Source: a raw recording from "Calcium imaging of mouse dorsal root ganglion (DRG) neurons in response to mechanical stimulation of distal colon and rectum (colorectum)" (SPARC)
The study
The authors image sensory neurons in T12 to S1 DRGs still connected to the colorectum ex vivo, applying distension, mucosal shear and then chemicals (acidic hypertonic solution, inflammatory soup), to characterize colorectal afferents and map which ganglia hold them.

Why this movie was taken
It is one recording of many, not chosen for what it shows, and may be uneventful. It films the L1 DRG of mouse 20200917 (saline group) in widefield; VGLUT2 sensory neurons express GCaMP6f (brighter when calcium rises). The stimulus, read from the file name, is graded colorectal distension (steps from 15 to 60 mmHg); onset times are not recorded. Only a small share of a ganglion's neurons serve the colon. Left: fluorescence as deposited, reduced in size. Right: same field, aligned, each spot's rise over its baseline relative to its surroundings (black none, white 7%), lightly smoothed in space and time. The right panel hides field-wide changes; focus shifts, movement or drifting debris can light it up, and rings or crescents when tissue shifts are probably dust on the optics. 175 frames, one kept in 7 of 1225, so brief events can be missed. No time stamps (complete recordings of this series last about 30 to 35 s); scale not recorded.

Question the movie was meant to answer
Do any neurons in this ganglion change their calcium signal during colorectal distension, and if so which, when and how?

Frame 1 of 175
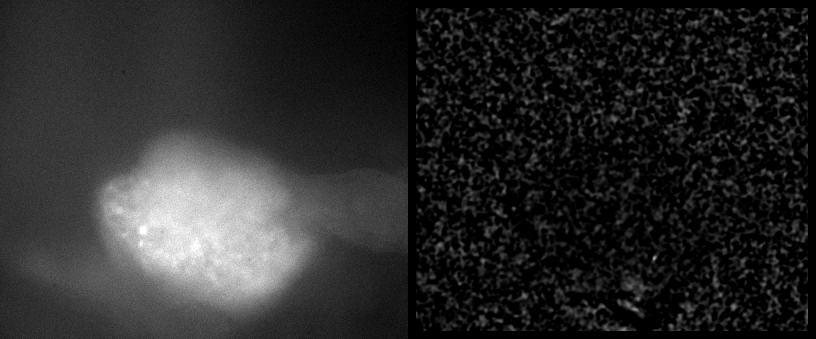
The L1 dorsal root ganglion holds the cell bodies of spinal sensory neurons, each with one axon branch running to the periphery and another to the spinal cord. The paler strand leaving one end of the ganglion is probably nerve or root. A few of these neurons may send endings into the colorectal wall. There, stretch is expected to open mechanosensitive channels and trigger spikes. Spikes that invade the soma open voltage-gated calcium channels, and GCaMP6f then brightens within a fraction of a second and fades as calcium is cleared. Graded distension from 15 to 60 mmHg asks which somata respond and at what load: low-threshold afferents should join early, high-threshold ones only near noxious pressures.

At the start, the ganglion appears to be at rest. VGLUT2 neurons glow diffusely because widefield light blurs stacked cells together, and a few somata clustered at the end away from the strand stand out. Their steady brightness could reflect strong expression, shallow position or raised resting calcium, so it is not evidence of firing. In the change map, only one tiny spot within the ganglion and a faint patch with streaks along its nearby margin exceed the noise. One frame cannot separate a calcium rise from slight tissue movement there.

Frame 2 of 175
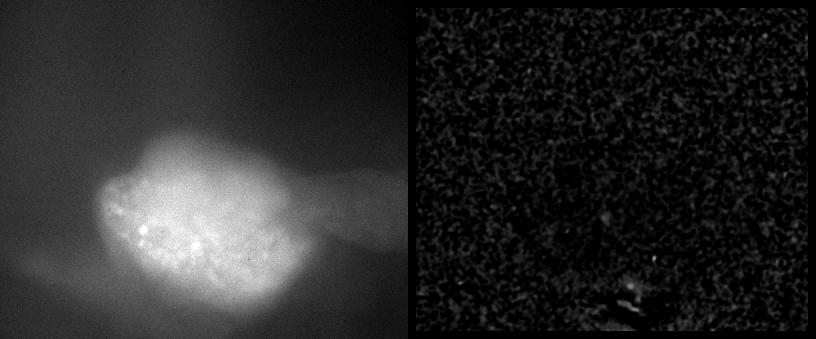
The ganglion stays mostly quiet over this step of roughly 0.2 s, but one neuron may be starting to raise its calcium. A faint, rounded patch about the size of a soma has appeared near the middle of the ganglion, where the change map was at noise level before. A short spike burst reaching a cell body below the surface could produce this, with overlying tissue scattering GCaMP6f light into a soft blur. It is only slightly above the flicker, so it needs to persist or grow before it counts as a response.

The patch near the ganglion's margin has tightened around a brighter centre, which could be a second soma. The streaks beside it follow the tissue edge, however, and suggest slight movement there. The tiny spot noted earlier lies beside a small dark speck in the fluorescence, so it is probably dust shifting relative to the tissue, not a neuron. With no pressure record, none of this can be tied to distension.

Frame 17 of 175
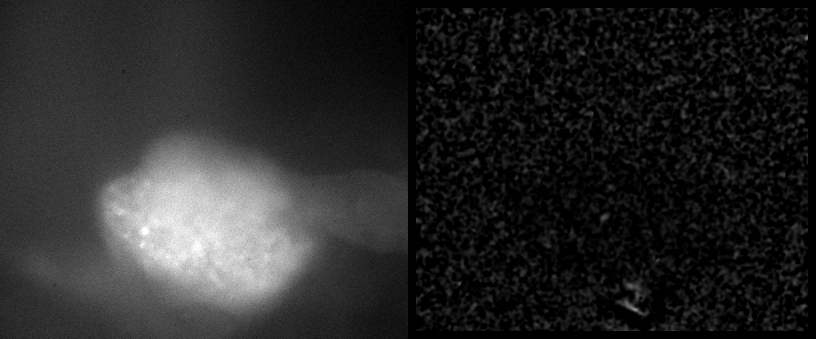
One neuron near the middle of the ganglion probably fires a burst, falls quiet and then weakly resumes within these roughly 3 s. Its smudge becomes a compact, soma-sized spot within a few tenths of a second, a rise of 4 to 5% that clearly exceeds the flicker. It then falls unevenly into the noise by about 2 s and returns as a weak spot. A fast rise and slower fall fit a GCaMP6f transient: spikes open voltage-gated calcium channels, then pumps and exchangers clear the soma. The weak return could be a few further spikes.

About 1.5 s in, the whole ganglion shifts toward the strand, relative to dust fixed on the optics, and stays there. Colonic distension could pull it through its attached nerve, but that is a guess. The neuron was active before this shift and dims around it, so the pull did not start its firing, although movement may exaggerate the dip.

The rounded centre at the margin breaks into angular streaks, as movement would cause. The tiny spot beside the dark speck fades, which fits dust whose alignment with the tissue changed.

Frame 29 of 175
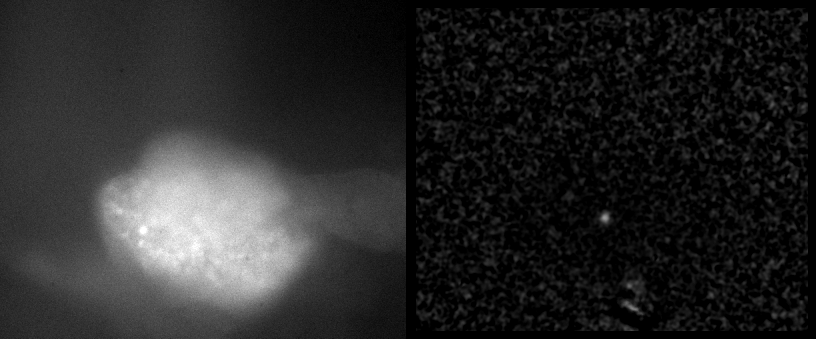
The neuron near the middle of the ganglion raises its calcium again, in its strongest bout so far. Over roughly 2 s, its weak smudge becomes a compact, round, soma-sized spot. It stays in place, dims slightly partway through, then reaches its brightest level yet, a rise of about 6%. This uneven build-up would fit repeated spikes, each adding calcium before the last has been cleared, rather than a single burst.

Movement is a poor explanation: the ganglion keeps its shifted position relative to the dust, the brighter, sharper somata at the far end do not light up, and the streaks along the margin weaken slightly as this spot grows. The cell does not stand out in the raw fluorescence, probably because glow from neighbouring somata dilutes its small change.

No other neuron visibly joins it. A colonic afferent responding to stretch is possible, but without pressure timing, spontaneous firing fits equally well.

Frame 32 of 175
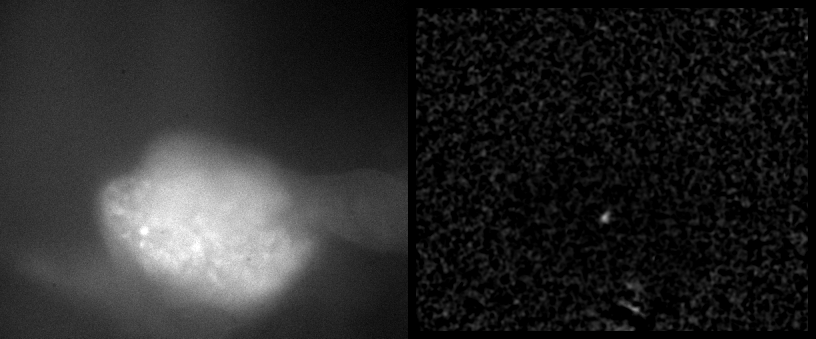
The neuron near the middle of the ganglion holds its raised calcium for roughly another half second, with no clear decay or further climb. GCaMP6f usually fades within about a second of a brief burst, so this plateau suggests that spikes are still bringing calcium in about as fast as pumps and mitochondria remove it. Slow clearance from a large DRG soma after an earlier burst could look the same over so short a time.

The signal stays in place, but its outline changes from round to slightly slanted and wedge-like. A soma filling with calcium should keep its shape, so noise or a slight tissue shift is probably contributing, and this tempers the earlier confidence that movement is a poor explanation. The margin still shows thin streaks along the tissue edge, as movement would.

No second neuron joins in. If distension is driving this cell, the response is sustained and confined to it, but the pressure step is unknown.

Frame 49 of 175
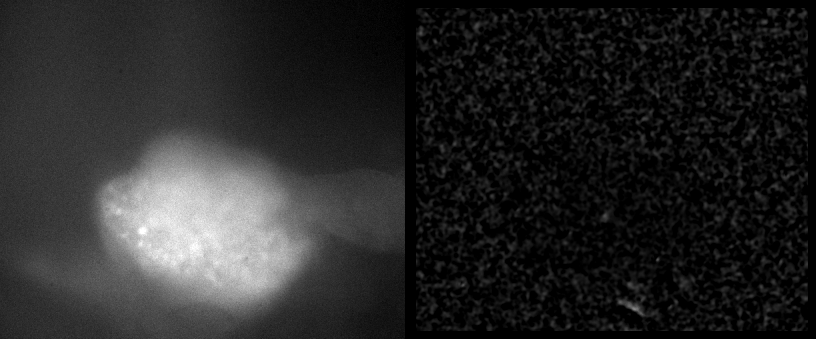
The neuron near the middle of the ganglion is now returning toward its resting calcium level. Its signal stays high for roughly another 1.5 s, then declines unevenly over about 1.7 s to a faint smudge, without moving. This rise, plateau and gradual fall fits a calcium transient. The decline is slower than GCaMP6f usually shows after one brief burst, so firing probably tapered off while pumps, exchangers and mitochondria cleared the calcium, though slow clearance in a large soma could contribute.

The ganglion slips back from the strand for about a second, then is drawn toward it again and held. The neuron keeps its calcium high while the tissue is slack and begins to lose it as the pull returns. If the pull reports colonic stretch, which is a guess, this is the reverse of what a stretch-driven afferent should do, so spontaneous firing becomes more likely.

The wedge-like outline was probably noise or that slip, because the spot soon became round again. The margin streak persists and lengthens as the cell fades, so the two do not share a time course. No other neuron clearly responds.

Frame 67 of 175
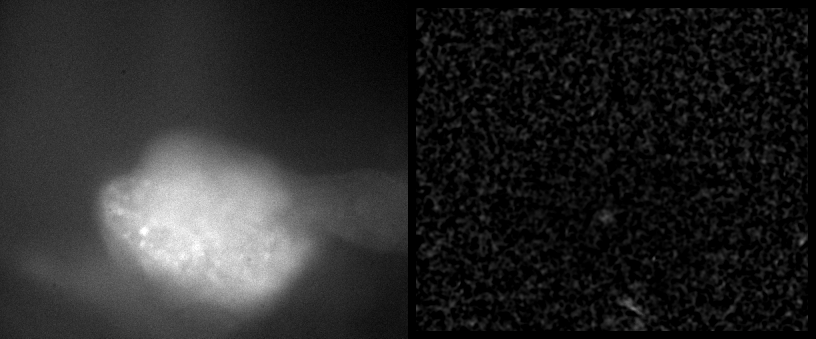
The neuron near the middle of the ganglion fires again, probably in two further bouts, so the return toward rest described earlier was only a pause. Its calcium signal recovers within about half a second, falls to a faint spot for roughly a second, then climbs to a clear, compact peak before declining. Such rises and falls at one fixed, soma-sized place fit intermittent spiking: each bout admits calcium through voltage-gated channels, and clearance lowers it between bouts. The margin streak does not follow this rhythm, which favours calcium over movement for the peaks.

The ganglion stays drawn toward the strand through both rises and slips back only in the last half second, as the second bout is already declining. The bouts therefore come and go under a steady pull. The slip, not a loss of focus, probably explains the final broad, dim smudge and a new spot beside the strand's edge, because the bright somata stay as sharp as before.

No second neuron convincingly joins. Colonic contractions could drive irregular bouts, but spontaneous firing remains possible.

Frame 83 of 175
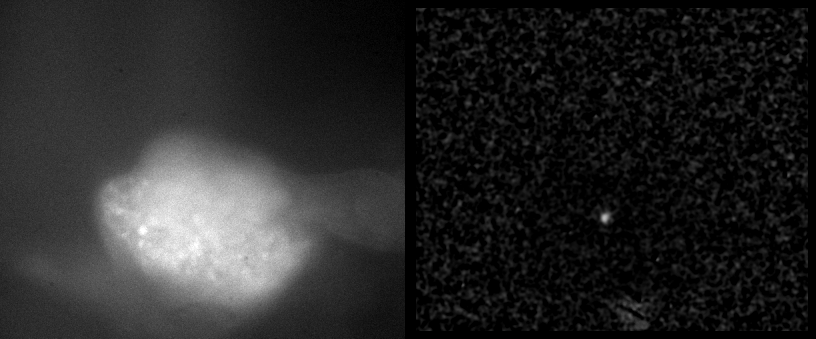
The neuron near the middle of the ganglion resumes firing, probably for most of the next 3 s, and ends with a strong calcium signal. Its smudge sharpens into a compact spot within about half a second, dips slightly, then builds unevenly to a round peak of about 7%. It stays clearer throughout than in its earlier pauses. Spikes are therefore probably arriving often enough for voltage-gated calcium entry to keep pace with, and then exceed, clearance.

About a second in, the ganglion is drawn toward the strand a third time and held. The neuron had already resumed firing while the tissue was slack, so the pull did not start this bout, although the stronger build-up follows it. The spot stays in place while the margin streak spreads into a dim patch split by a dark line, as expected when a tissue edge shifts. This difference further favours calcium in the soma over movement. The spot beside the strand disappears, which fits its earlier reading as an artefact.

No second neuron joins. Higher colonic pressure could have strengthened the firing, but without the pressure record, ongoing spontaneous bursting remains possible.

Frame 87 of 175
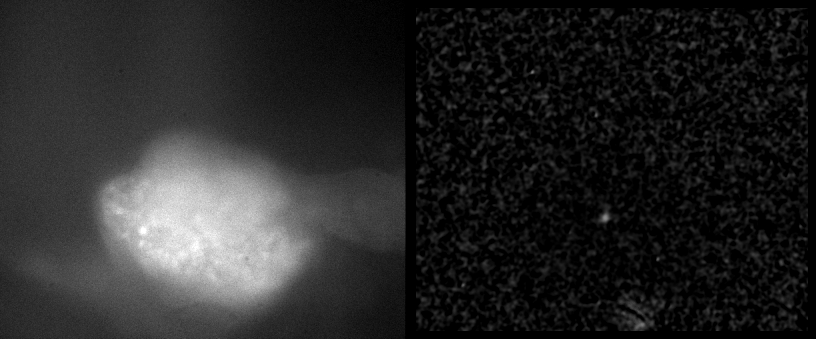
The neuron near the middle of the ganglion passes its peak and starts to lose calcium, so its firing has probably slowed or paused. Its signal holds near maximum for the first fraction of a second, then dims over roughly half a second to a weaker spot that is still clearly above the noise. Once fewer spikes open voltage-gated calcium channels, pumps, exchangers and mitochondria lower soma calcium, and GCaMP6f follows with its own lag. The partial fall cannot distinguish complete silence from slower firing.

As the soma dims, the patch at the margin spreads into several curved, nearly parallel bands. That pattern suggests out-of-focus dust on the optics shifting relative to the tissue, rather than only the tissue edge proposed earlier, and it argues further against a second responding cell there.

No other neuron joins. The decline could reflect adaptation to held stretch, a pressure change, or the end of a spontaneous bout.

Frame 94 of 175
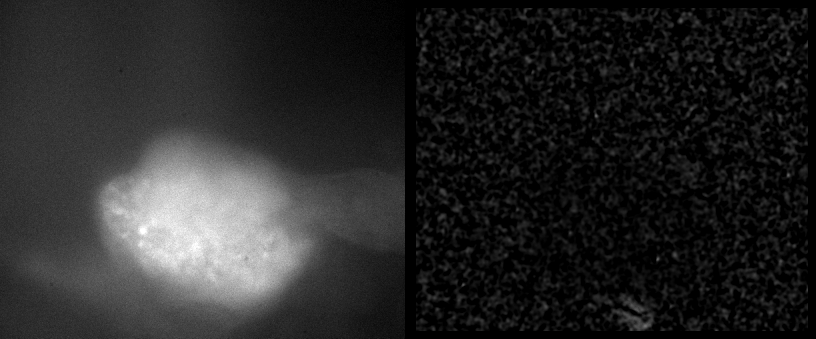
The neuron near the middle of the ganglion has probably stopped firing, because its calcium falls to the noise level. Measured from its peak, the whole fall takes nearly 2 s, much like the earlier decline, but its later part is fast: about two thirds of the remaining signal goes in roughly 0.6 s. With voltage-gated channels closed, pumps, exchangers and mitochondria would clear the soma at about this rate. Because this cell can clear calcium that fast, slow clearance in a large soma looks a weaker explanation for the plateaus, and continued spiking a stronger one. The bright somata at the far end keep their sharpness, so defocus is unlikely to have hidden the cell.

The ganglion stays drawn toward the strand throughout. If that pull reports distension, which is a guess, the cell fell silent without a release, through adaptation or because a spontaneous bout ended.

In the last frame, a very faint, broad haze appears near the strand end of the ganglion. It could be a deep, scattered soma beginning to respond, but it barely exceeds the flicker and must persist to count. The bands at the margin change shape but outlast the neuron's signal, again separating the two.

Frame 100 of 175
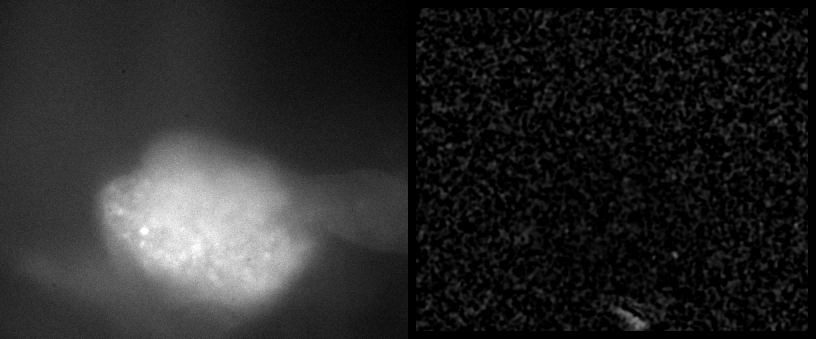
The neuron near the middle of the ganglion stays silent, or nearly so, for roughly another second. Its calcium signal barely leaves the noise, so the previous fall ended a bout rather than marking a brief dip between spikes. Occasional single spikes could still go unseen, because they may admit too little calcium to show through the overlying glow.

The broad haze near the strand end is lost in the flicker within a frame or two, so it fails the persistence test and gives no evidence of a second responder.

About halfway through, the ganglion slips abruptly back from the strand, ending its third hold of nearly 5 s. The margin bands tighten into a streak and the dust spot by the dark speck fades. A small bright point nearby keeps brightening gradually across the slip; it is smaller than the responding soma, so a small or deep cell and a shifting bright edge are both possible. A very faint patch also appears by the bright somata; displaced bright cell edges explain it better than firing.

The holds are so regular that a timed stimulus such as pressure steps is a good guess. The neuron fell silent before this release, so the release did not silence it.

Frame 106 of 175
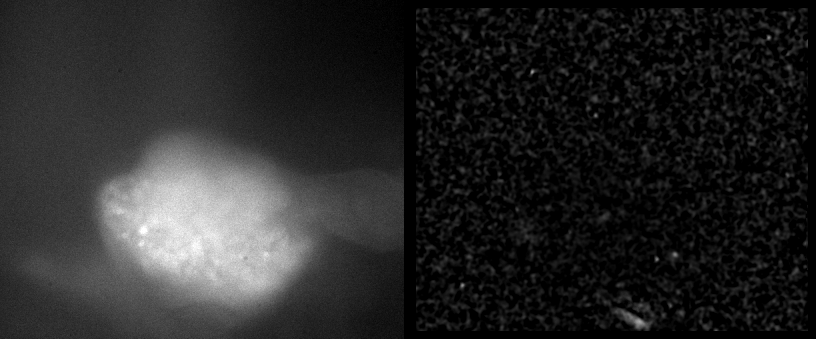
The neuron near the middle of the ganglion may be starting to fire again after about 2 s of near silence. Its place stays at noise level for most of this interval, then a faint smudge returns in the last two frames. A few spikes reopening voltage-gated calcium channels would give such a weak start, and this cell has restarted this way before.

At the end, the ganglion is drawn abruptly toward the strand a fourth time, farther than in any earlier hold. Pinpoint spots appear at that moment, several of them outside the ganglion where there are no neurons, so they are dust displaced relative to the tissue. The neuron's smudge is broader than these and begins just before the pull, which favours calcium, but it must grow or persist to count.

The small bright point near the dark speck also brightened before the pull, so it is not simply displaced dust. The patch by the bright somata lingers without brightening. A slow, weak calcium rise is possible there, but displaced bright cell edges still explain it better. No second responder is established.

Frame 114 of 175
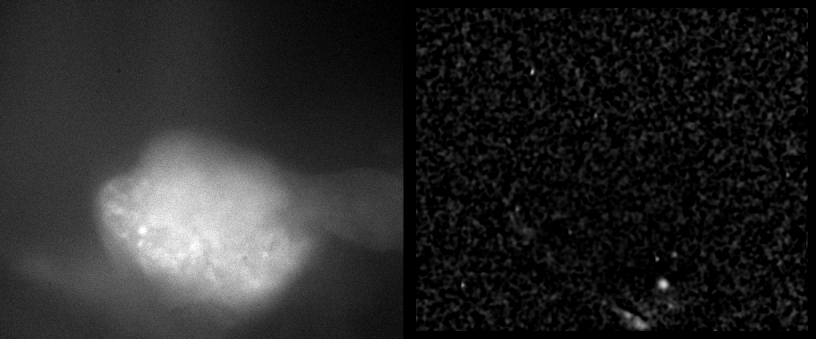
A second neuron, close to the ganglion's margin, now raises its calcium. Nothing stands out there at first. A faint smudge then becomes a round, soma-sized spot and brightens almost steadily over roughly 1.5 s to a rise of about 8%, without moving. Such a ramp fits a spike train whose calcium entry through voltage-gated channels outpaces clearance, rather than one brief burst.

The climb begins just as the ganglion is drawn toward the strand for the fourth and farthest time, so movement must be considered. However, the pull is complete within a frame or two and then holds still while the soma keeps brightening, and the dust spots stay small. Neither shares its time course. Earlier and smaller pulls left this cell at noise. If the pulls report pressure steps, as in the 5 s steps of 15, 30, 45 and 60 mmHg used in an earlier study of this kind [PMC6513768], the neuron behaves like a high-threshold afferent. Spontaneous firing, or excitation by the tug itself, remains possible.

The smudge at the first neuron's place fades within about half a second and flickers faintly once more, so a full restart failed. The two cells are not firing together.

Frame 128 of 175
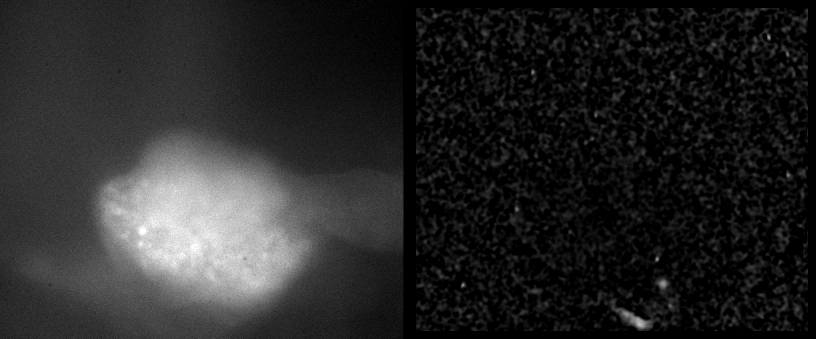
The second neuron, near the margin, stops accumulating calcium and then loses part of it, so its firing has probably slowed without ending. Its round signal stays near maximum, a rise of 8 to 9%, for roughly the first second, then sags over about 1.5 s to some 60% of its peak, still a clear spot in the same place. During the plateau, spikes probably let calcium in about as fast as the cell removes it; afterwards pumps, exchangers and mitochondria get ahead of sparser spikes.

The ganglion stays drawn toward the strand throughout, and the dust spots stay with it. A soma that rises, levels off and sags while the tissue holds still is not explained by a shift. If the pull reports a held distension, the sag would be adaptation, which mechanosensitive afferents commonly show.

The first neuron stays at noise level, and the faint patch by the bright somata fades without becoming a clear response. Two cells have therefore responded, at different times. Different colonic thresholds could explain this, but so could independent spontaneous firing.

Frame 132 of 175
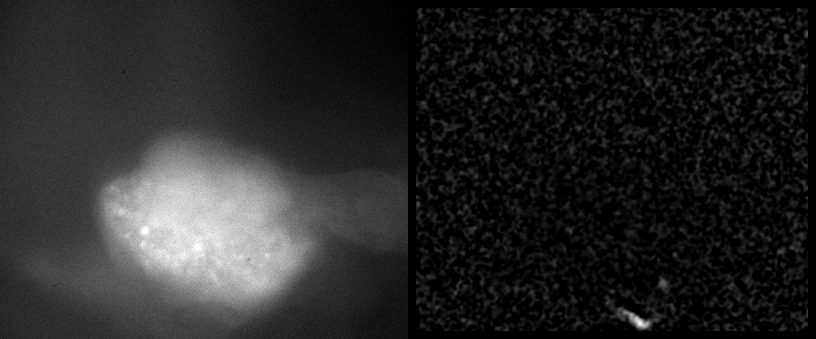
The second neuron, near the margin, holds its remaining calcium briefly and then loses it quickly, so its firing has probably just slowed sharply or stopped. Its round spot stays at a little over half its peak for roughly half a second, then drops within about 0.4 s to a dimmer, still visible smudge in the same place.

The drop comes as the ganglion slips back from the strand, ending a hold of nearly 5 s, and the pinpoint dust spots vanish as the displacement reverses. The neuron's activity therefore begins and ends with this pull. If the pull reports the strongest distension step, release would let mechanosensitive channels close, spikes cease and pumps and exchangers clear the soma. That is the simplest reading, but no pressure trace confirms it.

Because the fall and the slip coincide, movement could add to the drop. It cannot explain it all: the soma sagged before the slip and outlasts the dust spots. The margin streak brightens as the soma fades. The first neuron stays silent and no third cell joins.

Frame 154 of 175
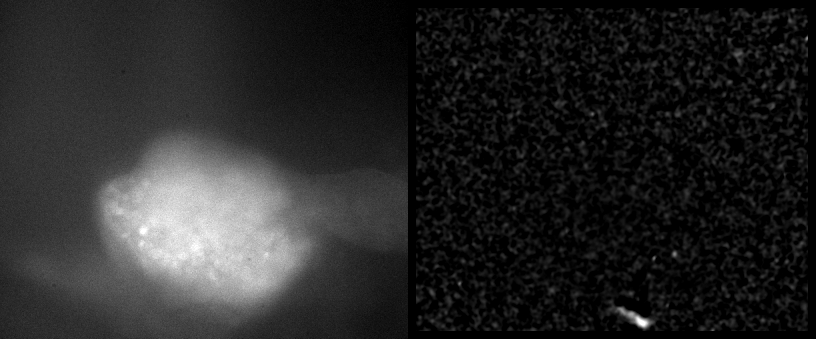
Both responding neurons reach rest, and the ganglion then stays mostly quiet for the remainder of these roughly 4 s. The second neuron, near the margin, loses its last calcium over about 1 to 1.5 s and does not recover. This smooth tail continues after the abrupt slip has ended, as expected of pumps and exchangers clearing a soma that has stopped firing, and not of a shadow that moved. The first neuron also remains in or near the noise, although single spikes could still go unseen.

The ganglion creeps slowly back to the position it held at the start of the recording. The small bright point near the dark speck brightens again about a second in, and the dust spot beside the speck follows roughly two seconds later, so the two are not in step. The point is smaller than the responding somata and does not follow the tissue's displacement. A small or deep cell is possible, but a bright edge changing focus is not excluded. The margin streak persists throughout without any neuron following it.

If the pulls report distension, the second neuron's silence fits released pressure.

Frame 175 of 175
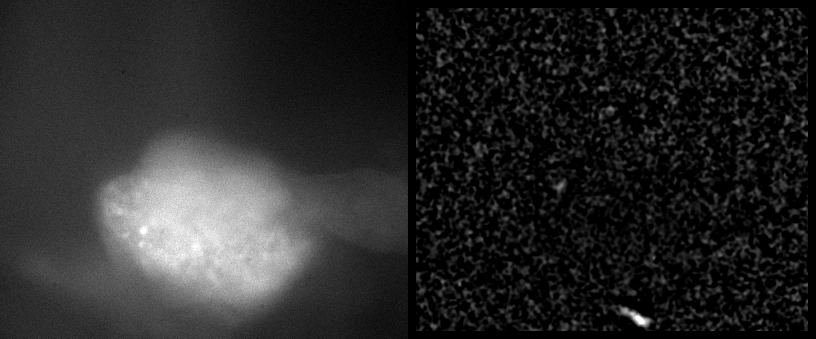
Two new neurons in the half of the ganglion away from the strand probably raise their calcium almost together, ending the quiet. Both places are at noise level at first. Two compact spots, one nearer the ganglion's edge and one beside the bright somata, then emerge within a few tenths of a second of each other and grow to rises of about 4%. The one by the bright somata peaks about a second later and fades within roughly another second, while the other stays clear to the end of the recording. Spike bursts of different lengths, followed by calcium clearance, would explain this.

Both lie several soma widths from the two earlier responders, so they are third and fourth cells. They begin about 5 s after the ganglion slipped back from its last pull, and the tissue holds still as they rise, so neither a shift nor a new step explains them. Shared delayed drive, such as a colonic contraction, is possible; so is chance.

Overall, four neurons show transient signals, none sustained throughout. Only the second one's timing matches a pull on the ganglion, and without a pressure trace its threshold cannot be assigned.

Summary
Spinal sensory neurons in the L1 ganglion signal through spikes. When spikes invade the soma, voltage-gated channels admit calcium and GCaMP6f brightens, then fades as pumps, exchangers and mitochondria clear it. Times here assume a recording of about 33 s. Most of the ganglion stayed without detectable change. One neuron near the middle was active within the first half second and rose and fell in bouts of 4 to 7% until it went quiet near 17.5 s (frame 94), with only weak flickers afterwards. A second neuron near the margin climbed from about 20 s to a rise of 8 to 9%, sagged, dropped near 25 s and was at rest by about 26.5 s. Two further neurons in the far half rose together by about 4% from about 30 s. The ganglion itself was drawn toward the strand four times, held for 4 to 5 s each time and released (about frames 9 to 31, 39 to 64, 73 to 97 and 106 to 130), farthest in the last hold. The same movements occur at the same frames in another distension recording of this ganglion, and the last and largest also in one from another mouse. They probably mark the pressure steps, four of 5 s each in an earlier study of this kind [PMC6513768]. The margin streak probably reflects movement or dust.

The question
The movie answers partly. Two neurons very probably change their calcium, at different times, and two more probably do so at the end. The marginal one is the best candidate for a distension response: it was silent through the three smaller pulls, began with the largest (frame 106) and fell fast when that pull ended (frame 130). If the pulls are the pressure steps, it behaves like a high-threshold afferent recruited near 60 mmHg. The middle one was active before the first pull, fired through slack periods and was nearly silent during the largest pull, so it is probably not driven by distension. The last two began about 5 s after the final release, so they look spontaneous or delayed. None of this is proved: there is no pressure trace and no proof that these cells serve the colon. A small bright point near the dark speck also brightened twice and stays unexplained. Sparse or deep responders could be missed.

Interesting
1. The ganglion's own movement may serve as a clock for the stimulus. I am fairly confident that the holds are stimulus-locked, because they repeat across recordings, less so that each equals one pressure level. Recording pressure together with the images would settle it.

2. The marginal neuron follows only the largest pull. A high colonic threshold would explain this, but the tug might have excited its axon directly, or the match could be chance. In the other recording of this ganglion, a blurred, soma-sized spot at about the same place brightened around the slack between the first two pulls and hardly during the largest, which weakens the threshold reading if it is the same cell. Repeated steps at one focal depth, and tugging the nerve without distension, would test it.

3. The middle neuron's two long declines each took nearly 2 s from peak, but the second ended quickly, losing two thirds of what remained in about 0.6 s. Firing may taper first and then stop. I am moderately sure of the fast ending, less of its cause. Recording spikes from its axon while imaging would separate firing from clearance.

